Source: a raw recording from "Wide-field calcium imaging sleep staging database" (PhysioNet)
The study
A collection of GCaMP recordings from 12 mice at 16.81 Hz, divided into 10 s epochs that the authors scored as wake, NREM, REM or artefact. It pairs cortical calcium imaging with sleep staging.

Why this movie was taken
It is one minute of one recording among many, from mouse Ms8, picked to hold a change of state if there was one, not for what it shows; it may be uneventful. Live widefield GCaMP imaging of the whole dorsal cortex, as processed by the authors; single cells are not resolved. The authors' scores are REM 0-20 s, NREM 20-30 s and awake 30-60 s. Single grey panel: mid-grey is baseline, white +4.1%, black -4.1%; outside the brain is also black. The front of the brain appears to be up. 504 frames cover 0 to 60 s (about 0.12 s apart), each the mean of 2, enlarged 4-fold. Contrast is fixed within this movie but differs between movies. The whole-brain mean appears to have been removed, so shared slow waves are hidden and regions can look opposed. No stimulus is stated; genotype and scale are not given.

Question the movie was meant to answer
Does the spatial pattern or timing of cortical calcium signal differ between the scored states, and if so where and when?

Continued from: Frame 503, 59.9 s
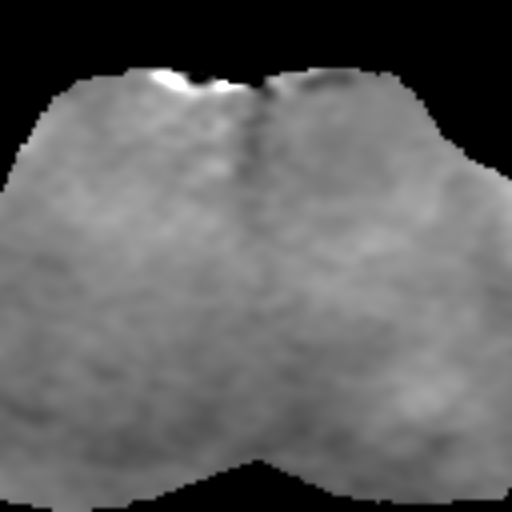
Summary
Cortical GCaMP reports pooled calcium from neuronal cell bodies and neuropil. Thalamic, callosal and neuromodulatory inputs probably set how regions balance, but with the whole-brain mean removed, only relative differences show.

In scored REM (0-20 s), posterior cortex stood above lateral somatomotor cortex. This division waxed and waned over seconds, strongest at 9.7-11.3 s (up to 3%), weak by 13.1 s and rebuilt by 16.0 s. It crossed into NREM at nearly full strength, relaxed by 22.9 s, was weakest at 26.8-28.0 s and returned from 28.8 s. In waking it peaked at 31.5-32 s and ran down to half or less by 38.4 s. The probable sagittal sinus and its branches then brightened abruptly from 40.2 s, partly reversing in a step at 44.0 s, which suggests brain movement plus venous blood change.

The balance then reversed slowly, crossing over at about 46.3 s, and by 50.6-51.3 s frontolateral cortex was above posterior medial cortex. A second disturbance came at 53.7-54.2 s. The reversal was nearly lost at 55-56 s, returned by 57.5 s and held to 59.9 s.

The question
The movie answers this partly. Spatial pattern differed over time, but not cleanly by state. The posterior-minus-somatomotor difference averaged about 1.7% in REM, 1.3% in NREM and 1.6% in the first 10 s of waking, then 0.3% and -0.8%. So the front-to-back division marks none of the states, and it was also weak in REM at 13.1 s. The clear reversal, with frontolateral cortex high and retrosplenial and medial visual cortex low, appeared only late in waking. In another minute from this mouse NREM showed the reversed map, so its sign alone cannot label a state. There and in one minute from a second mouse, the balance was on average more posterior in REM than in NREM, as reported elsewhere [PMC9653484].

In timing, a small front-against-back alternation near 1.4 Hz was irregular early in REM, regular by NREM and in waking up to 40 s, and slower, near 1.2 Hz, late in waking. It showed no progression across the cortex, and breathing or heartbeat could produce it. No travelling wave was identified, and mean subtraction hides slow waves shared across cortex. One bout of each state, with one 10 s NREM epoch, cannot establish a state difference or time a transition.

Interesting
1. The regional balance fluctuates within REM, collapsing around 13.1 s and recovering by 16.0 s. REM may contain substates, such as phasic and tonic periods. Vessels turn relatively dark as the division weakens, near 3.3 and 13.3 s, so blood volume or a removed cortex-wide brightening may take part. The fluctuation is fairly certain, its cause is not. Recording eye movements, whisking, theta rhythm and haemoglobin across many REM bouts, with the global signal restored, would test it.

2. Frontal motor cortex in one hemisphere rises laterally at 26.5-28.0 s, before the scored awakening, and the raised area then extends toward the midline. Local motor circuits might activate early in arousal. Confidence is low, because similar asymmetry occurred in REM. Aligning many awakenings to EMG and limb video would show whether it recurs and matches the moving side.

3. The sinus and vein-like branches brighten twice in waking (40.2-40.8 and 53.7-54.2 s). The first disturbance precedes the reversed map, while the second interrupts it. The reversal also begins before the vessels fade at 49-50.6 s, so refilling blood alone does not explain it. Movement may expel venous blood, or arousal could drive both. The vascular pattern is clear, the link is speculative. Haemoglobin reflectance, motion tracking and mice expressing calcium-insensitive GFP would separate these.

